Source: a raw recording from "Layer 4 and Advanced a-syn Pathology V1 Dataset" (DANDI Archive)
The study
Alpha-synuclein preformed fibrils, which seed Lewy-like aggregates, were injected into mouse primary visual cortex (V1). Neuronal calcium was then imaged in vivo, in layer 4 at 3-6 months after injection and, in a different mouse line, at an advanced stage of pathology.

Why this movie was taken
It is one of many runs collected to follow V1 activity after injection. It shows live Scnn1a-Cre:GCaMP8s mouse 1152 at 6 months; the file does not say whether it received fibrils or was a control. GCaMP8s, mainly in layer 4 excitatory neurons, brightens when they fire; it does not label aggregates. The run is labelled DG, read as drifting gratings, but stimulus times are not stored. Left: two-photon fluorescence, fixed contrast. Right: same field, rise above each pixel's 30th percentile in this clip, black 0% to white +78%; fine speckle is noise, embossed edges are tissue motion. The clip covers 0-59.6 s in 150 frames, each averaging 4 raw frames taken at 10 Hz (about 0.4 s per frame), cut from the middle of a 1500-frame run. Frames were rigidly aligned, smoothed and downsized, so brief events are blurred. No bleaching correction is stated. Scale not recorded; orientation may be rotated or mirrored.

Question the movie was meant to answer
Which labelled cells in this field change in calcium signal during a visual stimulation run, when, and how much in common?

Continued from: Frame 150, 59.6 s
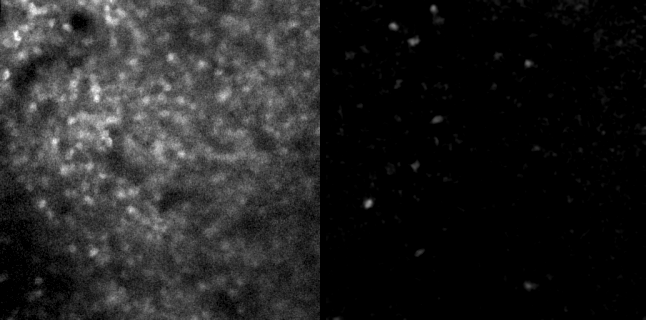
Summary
Layer 4 excitatory neurons receive thalamic and local input. Their spikes admit calcium, which GCaMP8s reports. Small subsets of these cells were active at a time, and membership kept changing. About a dozen cells stood out at 0 s, and a first broad surge ran from about 4 to 11 s. Activity then passed through successive scattered or local groups, including a row of three at 18.0-19.2 s, a group near the large dark gap at 22-24 s and a widely scattered group at 28.8-29.6 s. A lull followed from about 32.4 to 36.4 s, when a neighbouring pair and one field-edge cell stayed prominent. Sparse activity continued until a second surge at 42.8-48.0 s, which narrowed to two dominant cells by 54.4 s; others near the gap joined by 59.6 s. Responses typically lasted about 3 s and some over 9 s, far longer than sensor decay, so repeated spiking probably sustained them. The neuropil rose and fell about every 4 s, with the sparse side leading the dense region by roughly half a second. Its steepest falls unfolded over about 0.4-1.2 s, left the pattern of resting cells largely intact and dimmed the dark gap far less than the tissue. They therefore fit withdrawn drive and calcium clearance better than stray light or a focal jump, though movement may have inflated the brief 10.0 s peak.

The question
Partly answered. The movie shows which cells change and roughly when: strong, compact rises distinguish different subsets at 0, 10.4, 24.0, 46.0 and 59.6 s. Coordination among cell bodies is modest. Some cells start nearly together (18.0-19.2 s, 28.8-29.6 s, and the dim-margin pair at 46.8-48.0 s), but staggered or alternating neighbours are more common, and cell onsets follow the 4 s rhythm only weakly. The neuropil is much more shared, and more cells tend to be active when it is high. In layer 2/3, neuropil responds to gratings more reliably than cells and is coherent over at least 200 µm (PMC5519560). The same 4 s period is strongest in that range in three of four other grating runs but absent from a spontaneous run of this mouse three months earlier, so the neuropil rhythm is probably stimulus-driven. Individual responses still cannot be assigned to gratings without stimulus times, and without treatment or aggregate labels no synuclein effect can be read.

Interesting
1. Some cells return after long gaps. One beside the dark gap stands out at 0, 37.6-43 and 59.6 s, and one beyond the dense region at 10.4 and 46.0 s. Repeated tuned input or recurring ensembles could explain this. Confidence is moderate for cell identity, low for cause; trial-aligned traces and shuffled controls would test it.

2. Some responses last seconds: the cell below the dense region, at the dim margin, stands out from 50.8 to 59.6 s, spanning about two cycles of the neuropil rhythm. Persistent drive or altered excitability is possible. I am fairly sure of the long elevation, less sure of continuous spiking. Faster imaging with targeted electrophysiology could separate spiking from slow calcium clearance.

3. One cell near the field's centre is persistently bright in raw fluorescence but waxes and wanes slowly: high near 12-18 and 48-50 s, low near 40-42 s and after 56 s. Tonic activity may be hidden in its baseline. Confidence is low, because it reaches the display ceiling and slow focus drift could contribute; full-run raw traces, volumetric imaging and a calcium-independent marker would help.

